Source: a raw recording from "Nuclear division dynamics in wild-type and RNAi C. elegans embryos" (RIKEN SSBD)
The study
A collection of 3D time-lapse recordings of early C. elegans embryos, either wild type (N2) or with one gene silenced by RNAi, made to measure nuclear division dynamics. Each silenced embryo can be compared with the wild-type recordings.

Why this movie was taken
It is one recording of many, of a single embryo after RNAi of dlc-1, which encodes a dynein light chain. It was not chosen for what it shows and may be uneventful. Imaging is label-free DIC, so there is no fluorescent marker and grey levels reflect optical relief, not the amount of any molecule. The six panels are six focal planes of the same embryo, 3.5 µm apart, in reading order (top left to bottom right); a nucleus can pass from one panel to the next, and the same object may appear in neighbouring panels. Scale 0.158 µm per pixel. 180 frames, 40 s apart, 0 to 119.3 min; time since fertilisation is not recorded. Anterior is not marked. Each frame was shrunk and divided by its median brightness, so overall brightness changes over time are not meaningful. Nine frames are missing and appear black. No wild-type embryo is shown alongside, and RNAi efficiency is not stated.

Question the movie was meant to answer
When, where and in what orientation do nuclei and cells divide in an early embryo with dlc-1 silenced, and does this differ from wild type?

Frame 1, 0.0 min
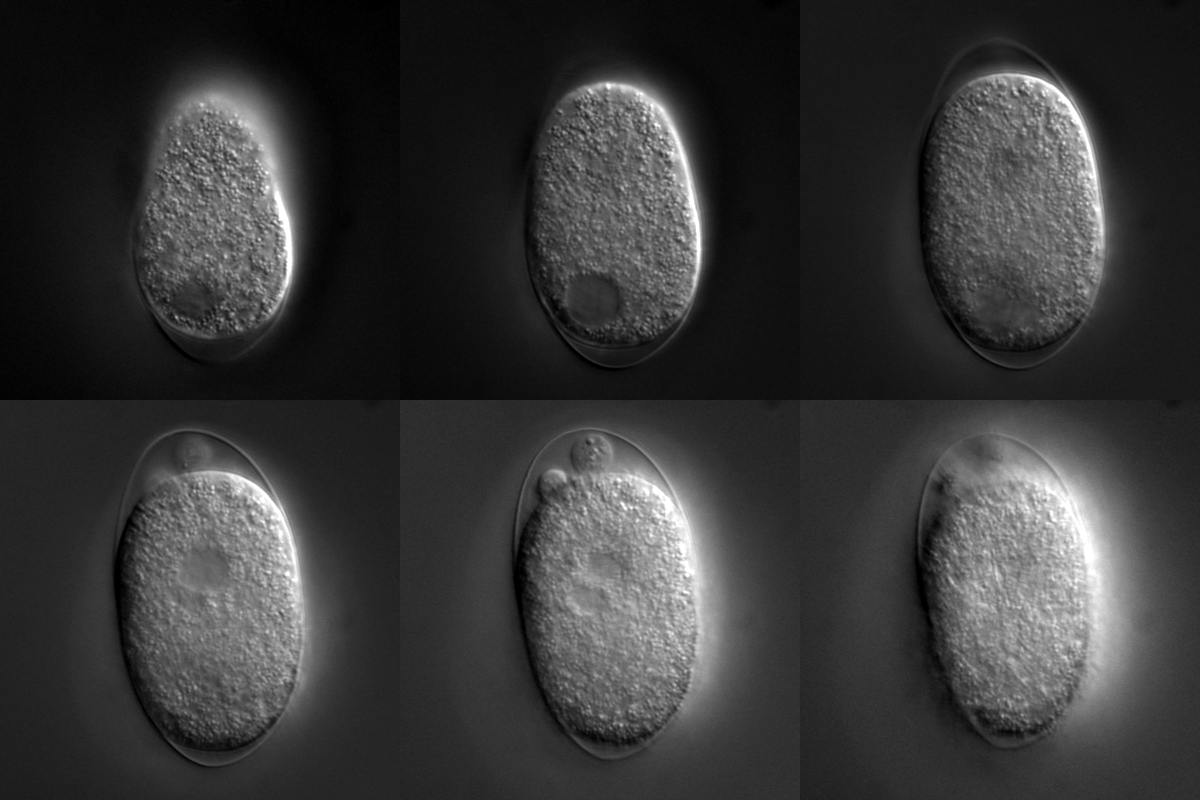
This is a one-cell *C. elegans* embryo inside its eggshell, before first mitosis. Normally, egg and sperm each contribute a pronucleus. The sperm also brings the centrosomes, whose microtubules let dynein, a minus-end-directed motor, draw the oocyte pronucleus posteriorly. The pronuclei meet, move to the centre and rotate with their centrosomes, and the spindle then forms along the long axis. Its posterior displacement makes a larger AB and a smaller P1. Dynein needs accessory chains, and the experiment asks which of these steps falter when the light chain DLC-1 is depleted.

The cell is undivided, with yolk granules excluded from its smooth nuclei. One large pronucleus lies close to the cortex at the end opposite the polar bodies, so it is probably paternal and that end probably posterior. In deeper planes, clear nuclear areas occupy the half nearer the polar bodies, presumably maternal. They look like two adjacent areas in one plane, perhaps split maternal chromatin after faulty meiosis, or one nucleus cut obliquely. One polar body is strikingly large and granular, which also hints at abnormal meiosis.

The pronuclei are well swollen yet far apart. That could mean impaired migration, but a single frame cannot separate it from migration still to come.

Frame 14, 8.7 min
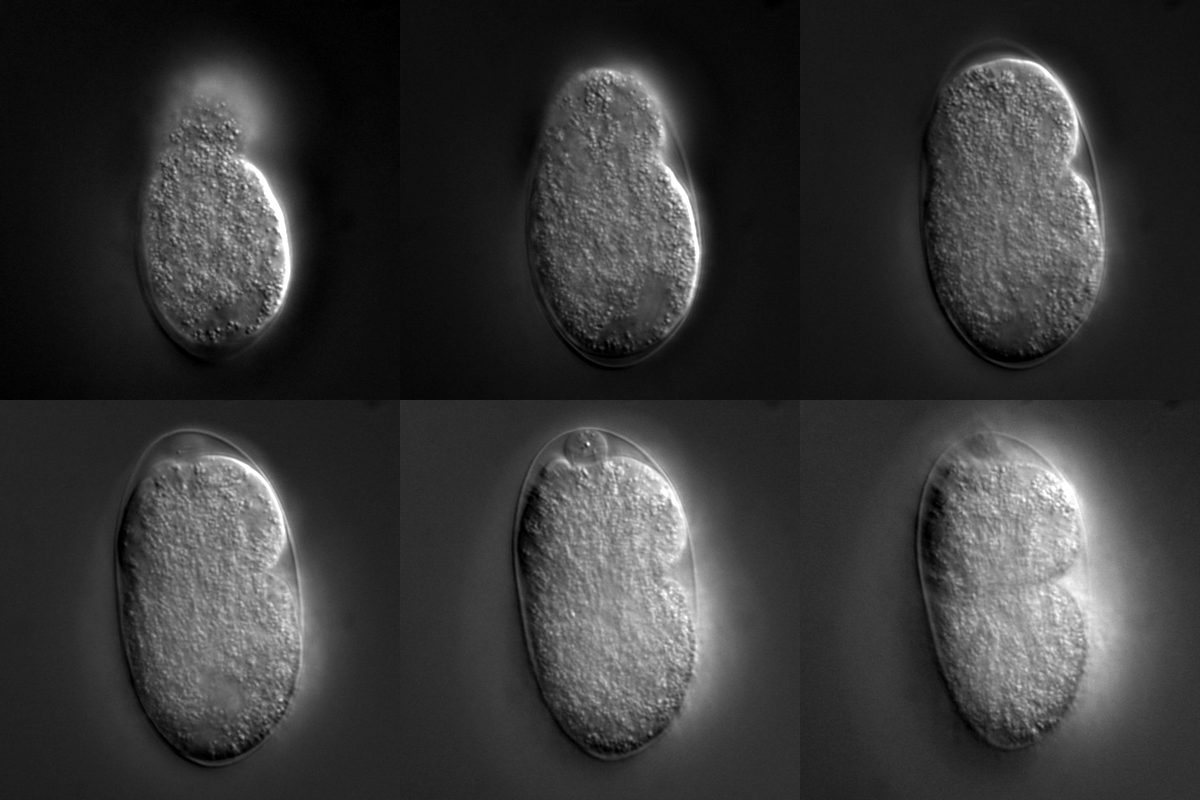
The embryo has entered mitosis without joining its pronuclei, although migration had begun. The larger maternal nucleus travels about 5 to 6 µm posteriorly in 2 min, from a third of the way along the cell to just short of its middle, and the smaller clear area moves beside it, which favours two maternal nuclei over one cut obliquely. The paternal pronucleus stays near the posterior cortex. In wild type, slow maternal movement accelerates after about 40% of embryo length and the pronuclei meet near 70% (PMC2991249). No acceleration or meeting occurs here, consistent with weak capture by dynein on sperm-derived microtubules, though mitosis may simply have intervened.

The paternal nucleus loses its outline by 2.0 min, the maternal ones only by 2.7 min, so their envelopes probably break down in turn. Such a maternal delay is known in mutants that fail in migration, and is attributed to distance from centrosomal signals (PMC2991249).

No central, long-axis spindle is recognisable. A yolk-free area persists near the posterior cortex, becoming a streaked patch there by 8.7 min. It is probably the spindle or its asters, still with the paternal centrosomes, though DIC cannot show chromosomes.

A furrow begins by 7.3 min, about five minutes after the nuclei vanish, and cuts in mainly from one side, crossing the deepest plane by 8.7 min. It lies nearer the polar bodies, marking off a smaller presumptive anterior part, unlike wild type. Division is incomplete in the middle planes.

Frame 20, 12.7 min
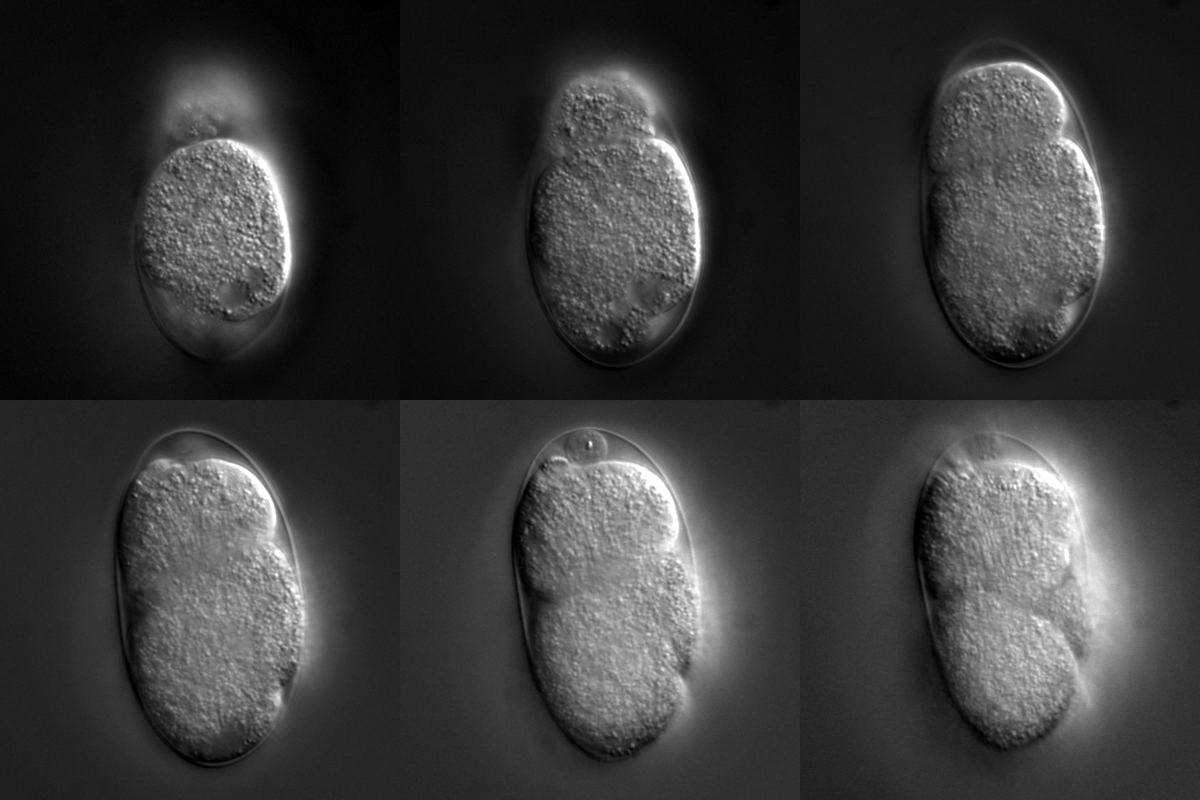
The embryo is trying to divide in more than one place, and the first cut is not clean. The furrow nearer the polar bodies deepens and becomes two-sided, pinching a smaller presumptive anterior part. The partition seen earlier in the deepest plane fades by about 10.7 min, before a cleft returns there by 12.0 min. That suggests partial regression, and a granule-poor band in the middle planes does not prove the two parts have separated.

By 12.7 min a second indentation cuts obliquely into one posterior flank, while the shallow posterior surface pulls away from the eggshell. It lies near the smooth areas that have become sharper at the posterior cortex, with yolk granules between them. These may be re-forming nuclei or asters from a small, posteriorly trapped spindle. In wild-type embryos, asters and the spindle midzone can each position a furrow; here a misplaced spindle probably separates those cues. No anterior nucleus is yet clear.

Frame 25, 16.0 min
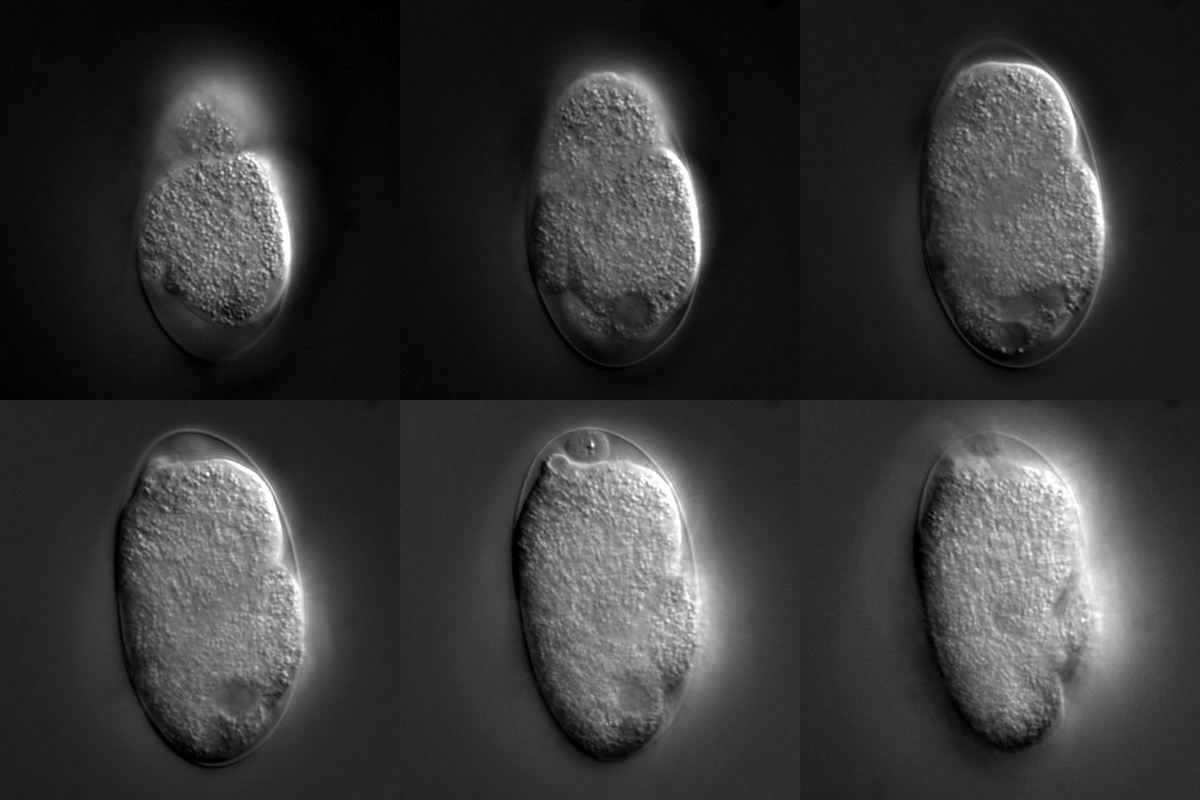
Cytokinesis is failing as the embryo leaves mitosis. The cleft in the deepest plane loses its far side between 13.3 and 14.7 min, and by 16.0 min granular cytoplasm is continuous across most of the former division plane. The oblique posterior furrow also relaxes, leaving a small lobe on the flank, while a one-sided notch survives nearer the polar bodies. Contractile activity at the cortex probably falls on mitotic exit; without a spindle midzone beneath the furrow, nothing stabilises the ingression, although DIC cannot show whether a midzone formed.

Meanwhile nuclei are re-forming. The smooth posterior areas round up into sharply bounded, yolk-free discs, at least two of them at different depths, supporting the earlier nuclear reading over asters alone. They remain clustered near the posterior cortex, as expected if a small, trapped spindle segregated chromatin there. Curved clefts around them may mark a partial posterior cell or just a folded cortex. No anterior nucleus is clear, so the maternal chromatin's fate remains unknown.

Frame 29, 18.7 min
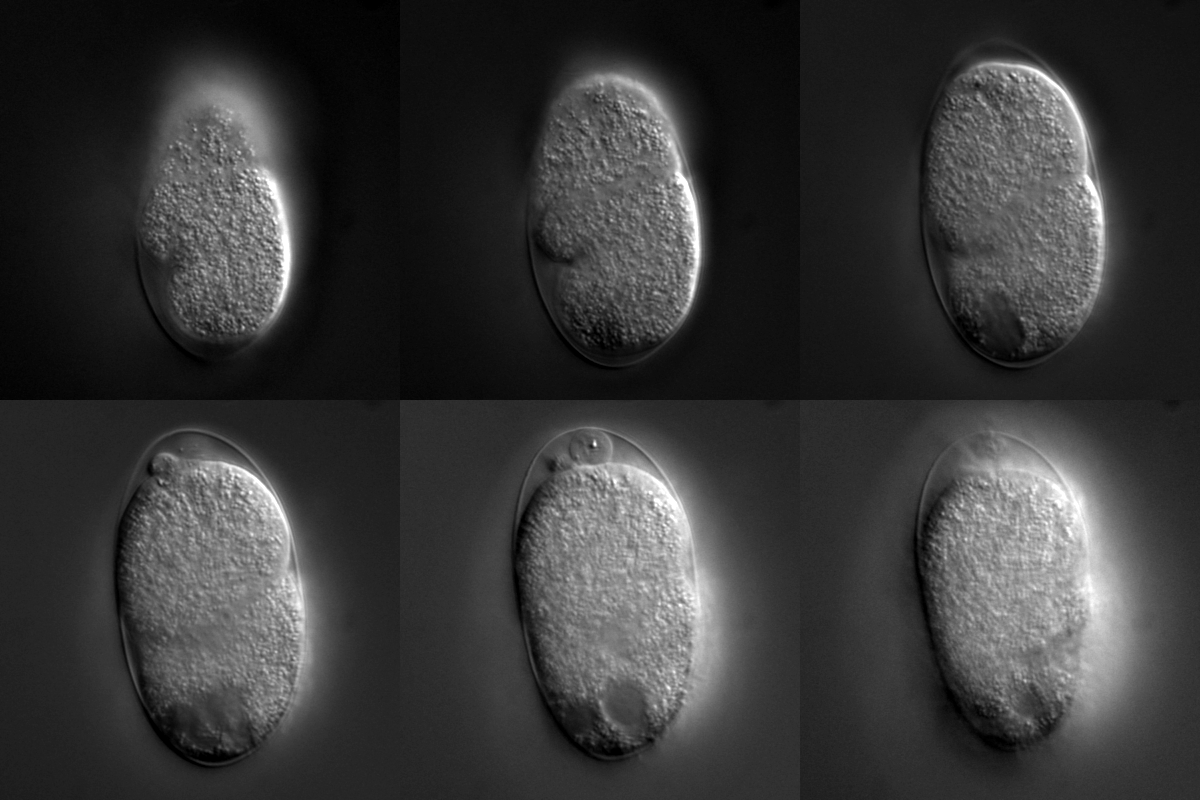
The embryo is settling into interphase as one largely undivided cell, with its nuclei growing at the posterior end. The smooth discs there enlarge and crowd together across the middle and deeper planes. One becomes a large, clear nucleus, and by 18.0 min a smaller disc appears in the deepest plane; the one near the upper surface drops out of that plane, so the cluster has probably shifted deeper. Growth fits nuclear import and chromatin decondensation after envelope assembly. Several nuclei in shared cytoplasm would follow from chromosome separation without completed cytokinesis, though their number and parentage remain uncertain.

The cortex relaxes unevenly. The flank lobe in the deepest plane is resorbed by 18.7 min, and the posterior surface refills the eggshell. Yet the anterior-side notch persists, and on the opposite flank a cleft sharpens in the upper planes. A granule-poor oblique band runs between them in one plane, so a partial partition remains possible. Local residual contractility or cytoplasm flowing back could shape these folds. No anterior nucleus is evident.

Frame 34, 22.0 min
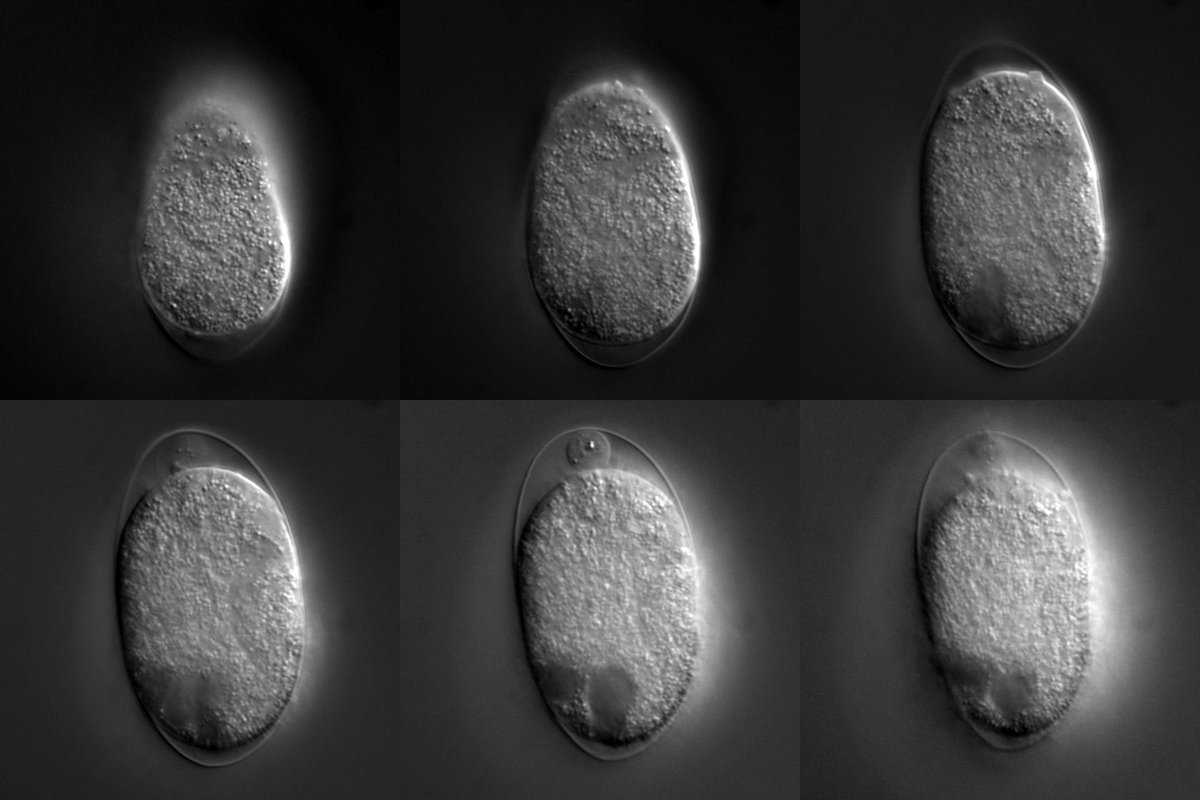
Cytokinesis has now failed completely, and the embryo is again a single cell with several nuclei. The flank cleft in the upper planes shallows by 20.0 min and is gone by about 20.7 min. The anterior-side notch flattens over the same period, and granular cytoplasm fills the former partition. This makes the partial partition I left open at 18.7 min unlikely.

Once smooth, the cell shortens. Its posterior surface pulls away from the eggshell from about 20.7 min, the anterior end draws back slightly, and small protrusions appear there by 22.0 min. Cortical tension has probably become more evenly distributed, perhaps rising as the next mitosis approaches, though DIC cannot show actomyosin.

The posterior nuclei keep growing. At least two large, clear ones now lie side by side in the deeper planes, separated by a thin band of granular cytoplasm. They have neither fused nor moved toward the centre, consistent with continued weak dynein-dependent centring. Their boundaries remain visible, so envelope breakdown has not clearly begun.

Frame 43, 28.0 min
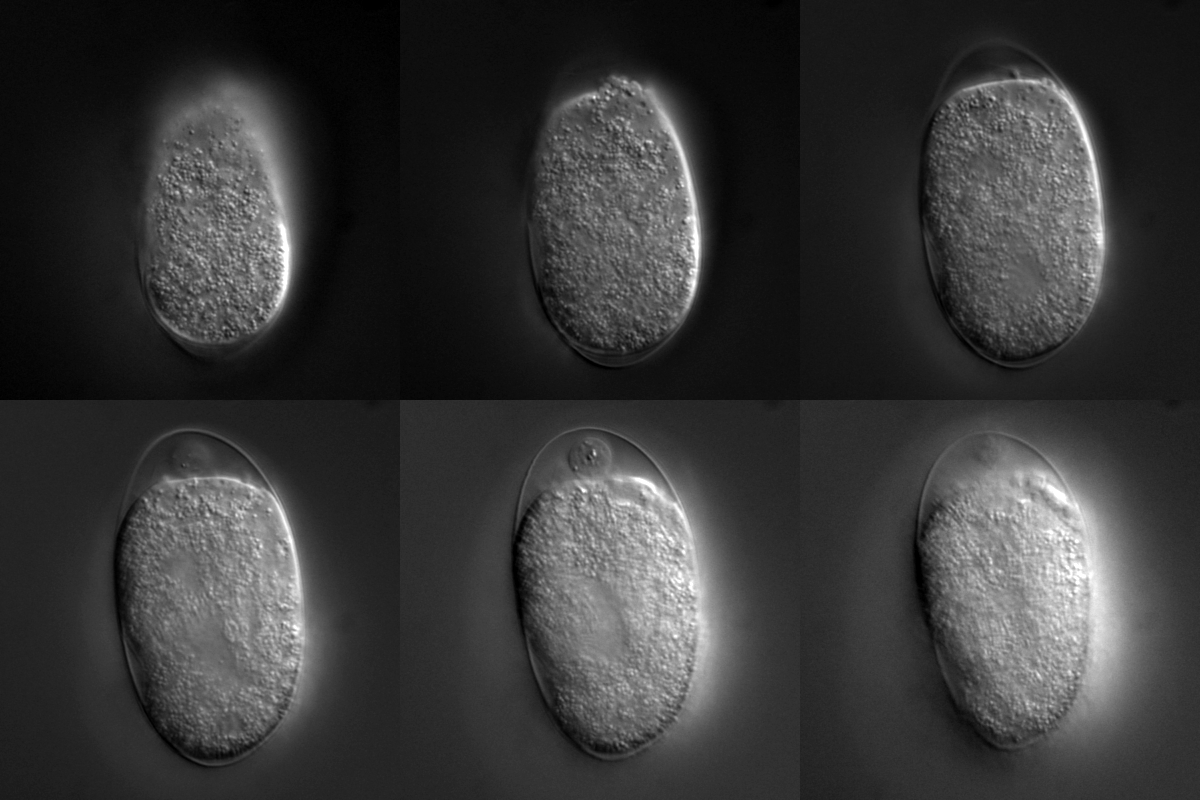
The embryo has entered a second mitosis as a single cell, showing that the cell cycle continues after failed cytokinesis. The clear posterior nuclei lose their sharp outlines between 22.7 and 24.0 min, probably through envelope breakdown, about 20 min after the first.

The mitotic apparatus then apparently moves inward. Only smaller smooth patches remain near the posterior cortex at 25.3 min. By 26.0 to 26.7 min a yolk-free area lies farther forward in the middle planes, and by 28.0 min a broad one sits near the cell centre, with a second paler area toward the anterior. These are probably a spindle and enlarged asters excluding yolk; several centrosomes sharing the cytoplasm could make it multipolar, but DIC cannot resolve poles. This qualifies my earlier reading of persistently weak centring: residual dynein or microtubules pushing on the cortex could drive it.

By 28.0 min the anterior surface has flattened and drawn back with small protrusions, while the posterior refills its eggshell. That suggests anterior contractility, but no furrow has clearly formed.

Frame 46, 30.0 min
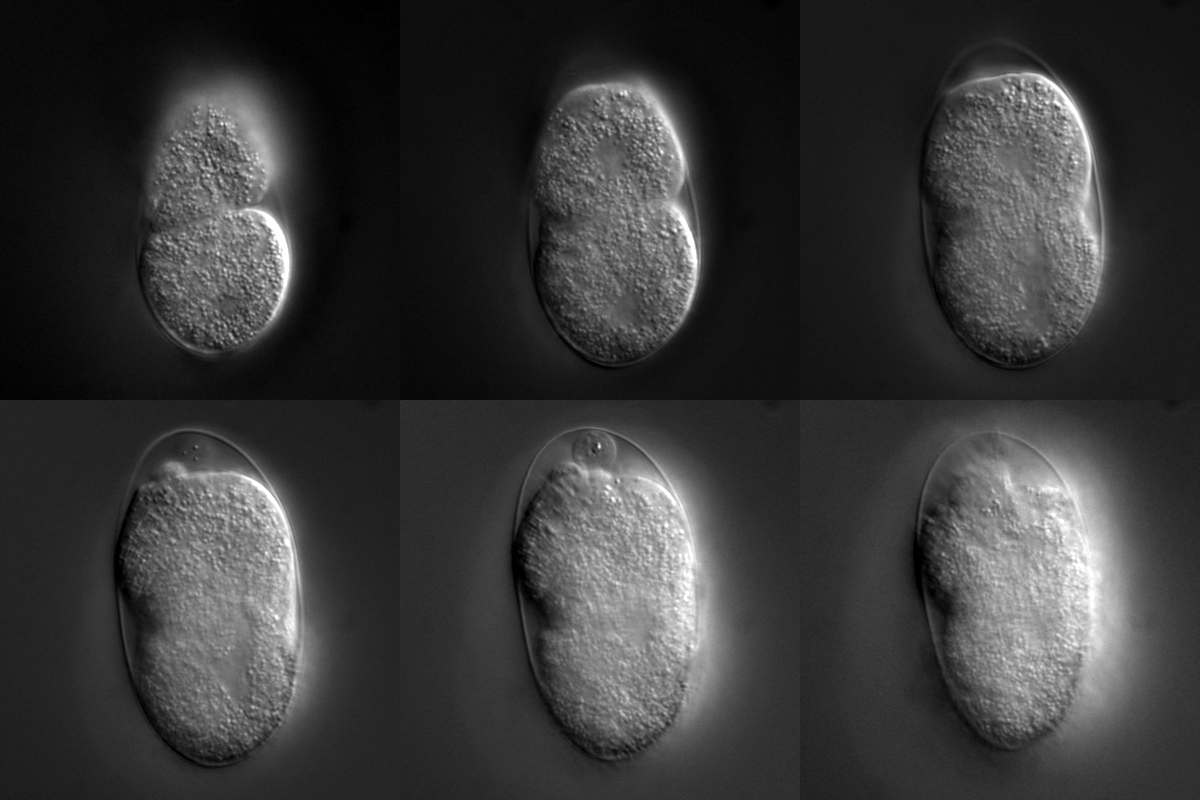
The embryo elongates its second mitotic apparatus along the long axis and attempts cytokinesis again between the separating yolk-free areas. The centres of these areas move from about 18 to 22 µm apart between 28.0 and 30.0 min, one heading into each half, which is most simply read as two asters of an elongating spindle. Dynein normally powers such separation, but in embryos depleted of dynein heavy chain, myosin-driven cytoplasmic flow still carries centrosomes about 15 µm apart by five minutes after envelope breakdown (PMC10627822), so this movement does not prove residual dynein.

Indentations appear on both flanks near mid-length at 28.7 min, about five minutes after the nuclei lost their outlines, much the same delay as in the first mitosis. By 30.0 min the furrow almost crosses the uppermost plane and notches both sides of the next, but the deeper planes show only shallow dents over continuous cytoplasm. The cell is therefore closing asymmetrically from its upper surface. This geometry could align astral and midzone cues better than the trapped first spindle did.

The posterior area is drawn out along one flank in the middle planes, keeping a multipolar arrangement possible. Anterior protrusions shift toward the polar body, probably reflecting uneven cortical contraction. Whether this furrow will complete is still open.

